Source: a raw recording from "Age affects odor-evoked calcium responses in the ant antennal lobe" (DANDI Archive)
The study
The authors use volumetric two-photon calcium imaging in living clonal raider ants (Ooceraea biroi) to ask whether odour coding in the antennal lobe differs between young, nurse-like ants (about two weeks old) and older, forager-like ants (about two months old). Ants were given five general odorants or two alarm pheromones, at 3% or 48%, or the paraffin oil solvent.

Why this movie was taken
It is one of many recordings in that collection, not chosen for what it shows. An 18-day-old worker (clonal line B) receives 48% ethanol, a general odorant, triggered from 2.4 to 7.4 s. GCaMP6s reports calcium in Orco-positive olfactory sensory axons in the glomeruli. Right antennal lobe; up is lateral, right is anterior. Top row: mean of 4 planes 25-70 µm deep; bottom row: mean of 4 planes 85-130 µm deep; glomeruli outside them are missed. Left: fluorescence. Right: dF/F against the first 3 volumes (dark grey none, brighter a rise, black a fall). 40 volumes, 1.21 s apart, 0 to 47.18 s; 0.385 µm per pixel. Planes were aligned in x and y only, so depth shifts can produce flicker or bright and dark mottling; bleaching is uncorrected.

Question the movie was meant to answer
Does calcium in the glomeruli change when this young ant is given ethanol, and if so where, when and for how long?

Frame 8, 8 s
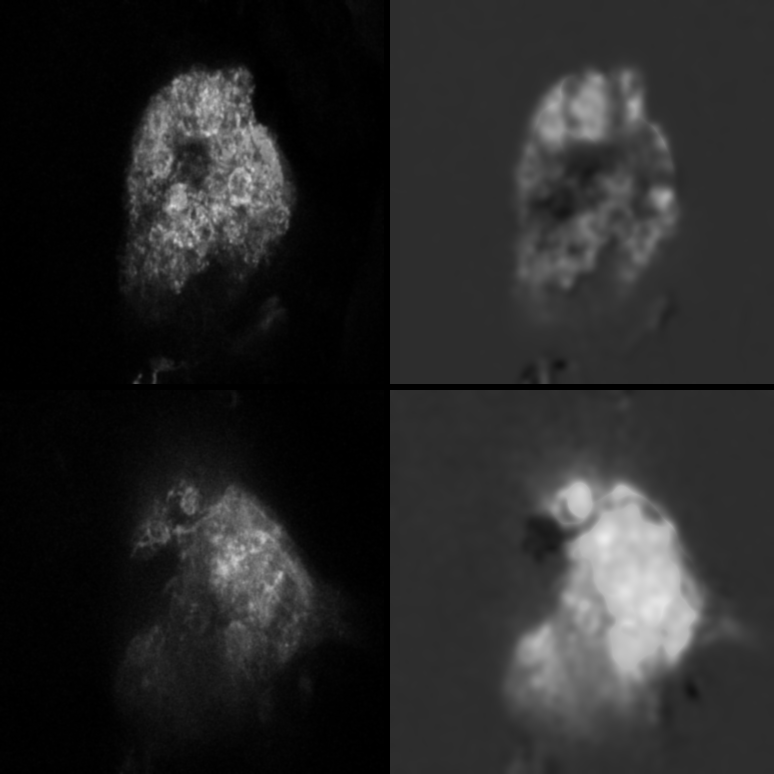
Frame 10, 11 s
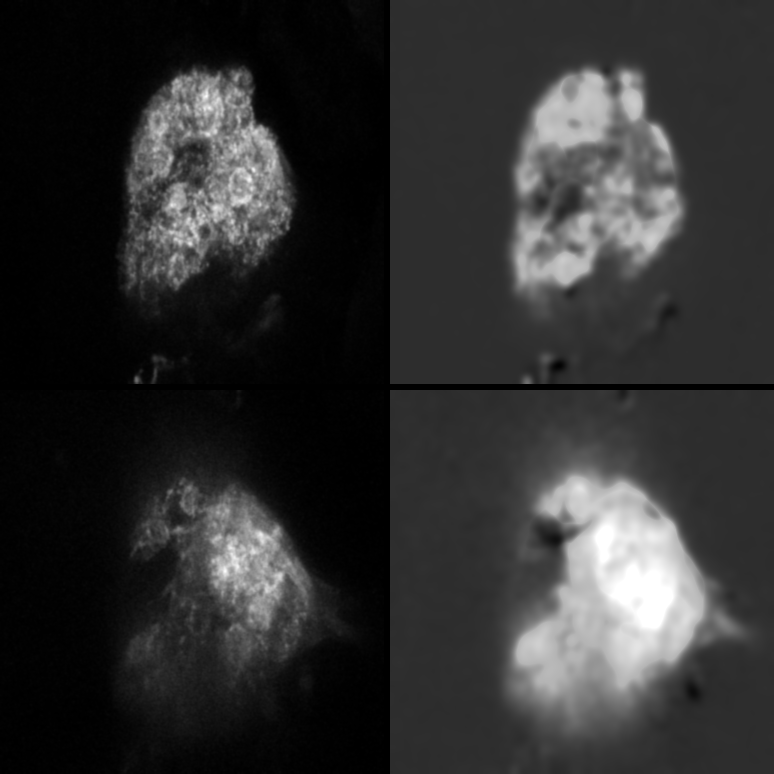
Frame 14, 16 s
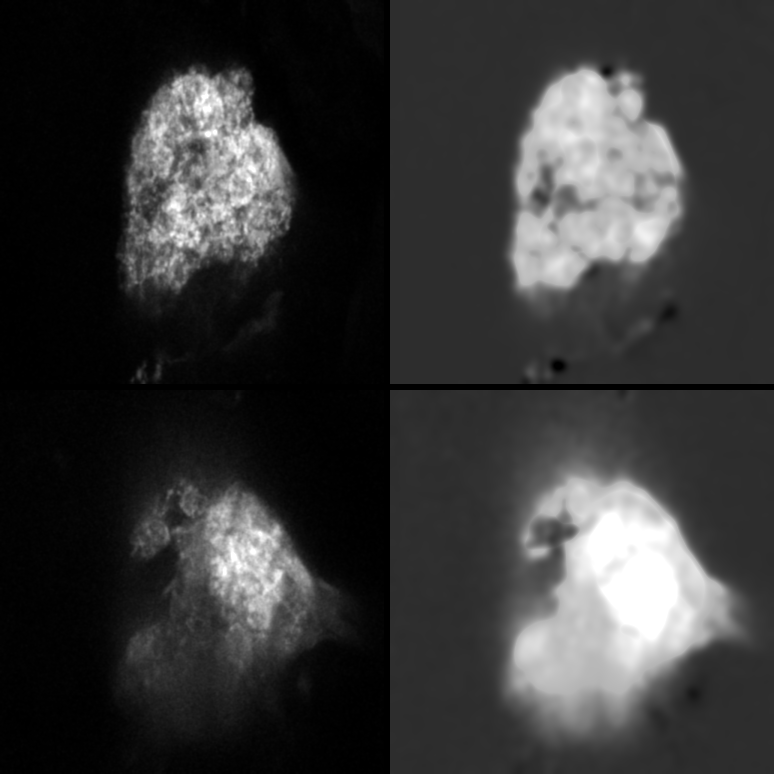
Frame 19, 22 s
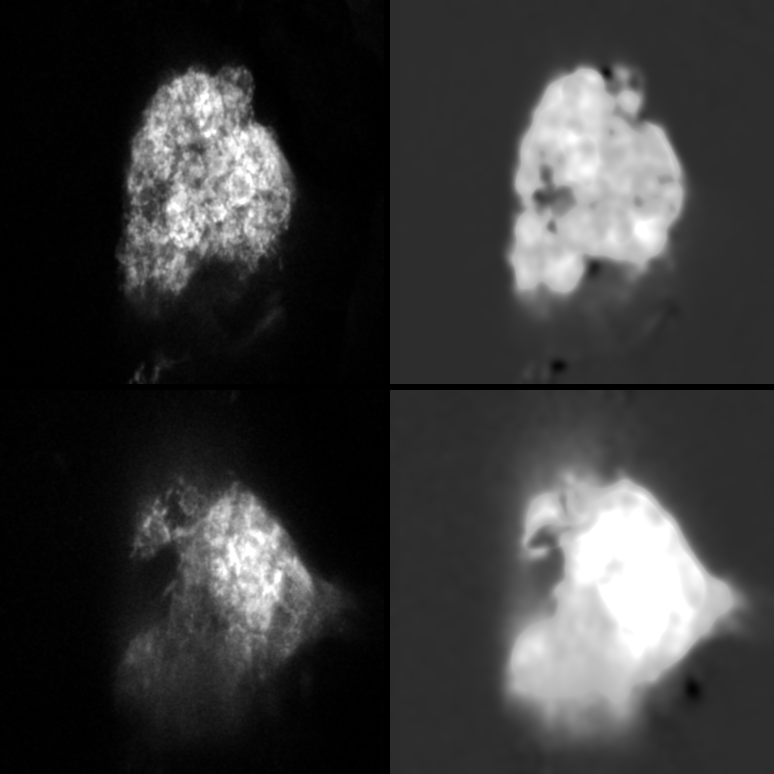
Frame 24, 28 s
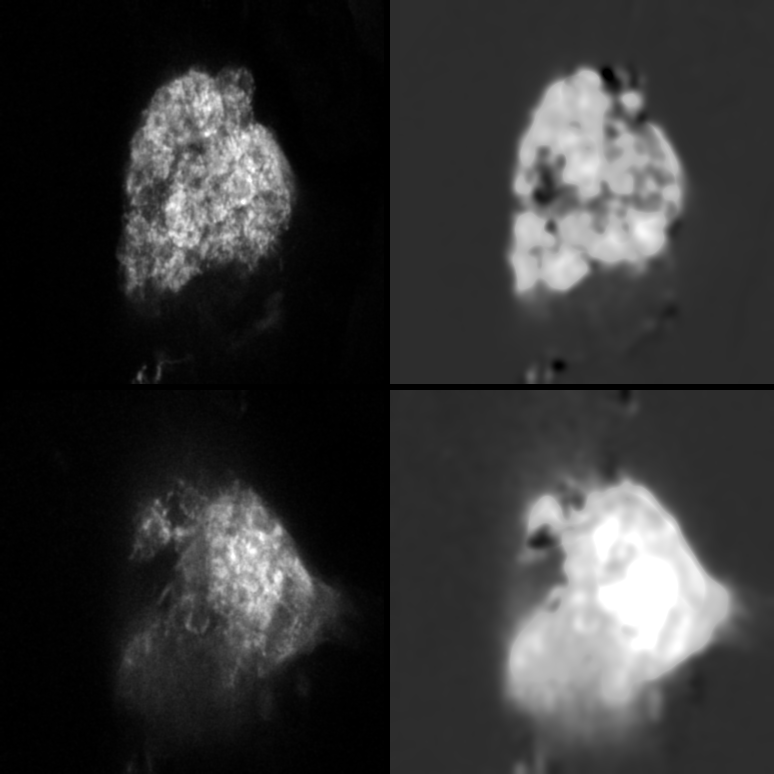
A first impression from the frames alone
Slow lobe-wide calcium event in the sensory axons that outlasts a 5 s odour pulse by tens of seconds. Frames: the deep core starts to brighten at about 7 s, the rise reaches nearly all visible terminals, peaks near 18 s and is almost over by 47 s. The notes put the peak at about 3.9 times (deep) and 2.3 times (shallow) resting fluorescence. Established: GCaMP6s decay after a 5 s pulse cannot by itself produce a rise lasting until 18 s, and a receptor-tuned odour should activate a subset of glomeruli. Inference: most Orco axons share a drive that ethanol may trigger but does not pattern. Candidates are synchronous firing of the sensory neurons, arousal or antennal movement, lingering vapour, a spreading-depolarisation-like ionic event, or a pH effect on GCaMP. According to the summary, this ant gave an equally large rise to 3-hexanone and a much smaller one in another ethanol trial, while two other young ants given ethanol lacked it. That points to a state of this animal rather than to ethanol coding. Drift adds to the pattern but is unlikely to explain both depths brightening together.

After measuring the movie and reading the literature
Ethanol puff precedes slow lobe-wide calcium surge
In one of four ethanol recordings from young ants, a five-second puff was followed first by a small local response and then by a calcium rise across almost the whole first smell centre that peaked 11 seconds after the puff ended and took about half a minute to fade.

An 18-day-old clonal raider ant smelled ethanol for five seconds, and fluorescence in its olfactory axons rose across nearly the whole antennal lobe. This full-size event occurs in 1 of 4 ethanol trials examined: once in this ant's two, never in two other young ants. The tests that would name its cause, namely isopropanol and solvent trials, trial order, full-stack registration and antennal recording, could not be run.

The rise is real: fourfold in the deep planes, 2.3-fold in the shallow ones, both peaking at 18.2 s, and 2.7-fold summed without a mask, above half-maximum until 31.5 s. Only 8 of 33 planes were averaged and the brain shifted in depth, so fold changes and late mottling are partly distorted, but drift is unlikely to lift both depths together this far.

The event has stages. At 4.8-6 s only lateral glomeruli respond, in a pattern matching the ant's other ethanol trial (deep r=0.86; null up to 0.59) and not its 3-hexanone trial (r=-0.49). From 7.3 s the deep core ignites, then the rest. A second step at about 16-18 s lifts both depths. As fluorescence climbs long after the trigger ended, indicator decay cannot be the sole cause.

The same ant's 3-hexanone trial shows a 4.3-fold deep event that begins directly in the core. The two large events have similar deep maps (r=0.75; null up to 0.44), but this is one pair in one ant. The shallow match is not useful, because it persists at 36 s when most signal has gone. The second ethanol trial shows a brief, weak form (1.35-fold deep). Readings at the nerve entry disagree and do not settle where the drive arises.

The nearest paper is the source itself. It reports that 48% 3-hexanone and isopropanol often activate large portions of the lobe in young but not old ants. The 3-hexanone event is therefore ordinary and, contrary to the first reader, weak evidence of an odd animal. What remains new is ethanol reaching this mode once, its sparse-then-wide order and its duration; the paper's peak window, frames 9-14, would partly miss it.

I commit to a genuine axonal calcium event, probably the published broad mode. The strongest rival is residual or swapped isopropanol. Lingering ethanol and arousal stay open; a spreading-depolarisation-like event is less likely. Spread among sensory dendrites, suggested by carpenter-ant anatomy, and modulation of terminals are untested ideas.

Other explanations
Contaminated, carried-over or swapped odour, chiefly isopropanol (about 25%): it often gives broad responses in young ants at 48%. The early map argues against 3-hexanone (deep r=-0.49), but isopropanol may share ethanol's glomeruli. Not excluded.
Lingering ethanol or varying antennal exposure (about 15%): would explain the slow rise and second step. Against: the other three ethanol trials are small or brief.
Arousal or movement with neuromodulation (about 15%): the brain moved more in the two large events (structural correlation falls to about 0.5-0.75) than in the weak trial (about 0.8), which fits, but cause and consequence cannot be separated.
Depth drift or averaging alone (about 4%): the rows are means of 4 planes each, 8 of 33 planes in all, so drift can move bright tissue between sampled and unsampled planes. It could make mottling, inflate the fold changes in the dim deep row and blur the late map. It is unlikely to make a 2.7x rise in the sum of planes spanning 25-130 um with both rows up together; full-stack integration was not possible.
Spreading-depolarisation-like event (about 7%): size and reversibility fit; against are the staircase rise, and a similar event in the same ant's 3-hexanone trial with onset following the stimulus.
pH or other indicator effect (about 5%): not testable here.
GCaMP6s off-kinetics: excluded as sole cause, since fluorescence still climbs at 15.7-18 s.
(Categories overlap.)

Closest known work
Nearest: PMC11265976 (opened, passages plus Methods). Same: ants, assay, broad activation in young ants. Differs: 3-hexanone and isopropanol, not ethanol; no time course or sparse-then-wide order in the passages read. Left as new: one ethanol trial reaching that mode, its order and its duration.
PMC10334690 (authors' earlier study, recalled; a check: not in the open collection; not read).
PMC5960692 (opened, passages): fly ORN axons show odour-specific prolonged and off responses; positive ones return to baseline within the 20 s recording; glomerulus-specific, not lobe-wide.
PMC6581506 (opened, passages): fly ORN-terminal calcium is sustained during long odour; not lobe-wide.
PMC6157317 (opened, passages): >100 ORN processes per carpenter-ant basiconic sensillum, morphology and innexin labelling suggesting gap junctions; no function shown.
PMC13733831 (abstract only): late-pupal clonal raider ant OSNs show rhythmic synchronous calcium events in both antennae; spontaneous and pre-eclosion, not odour-evoked in adults.
PMC5579280, PMC3236231 (not opened, search summaries only): insect spreading depolarisation under cold or ouabain/anoxia.

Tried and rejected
Drift as sole cause. Saturation and repeated frames. 3-hexanone vial swap, unlikely from early maps. A travelling wave: deep leads shallow by one volume only, at the sampling limit. Nerve-entry brightening as proof of an antennal origin: withdrawn, because two adjacent spots disagree and near scatter is not excluded. Shallow-map convergence: withdrawn, because similarity persists at 36 s. Suppression from late black patches: confounded with drift. Earlier paper of the authors unavailable. PMC9941220 and PMC3499765 gave no match for the words searched.

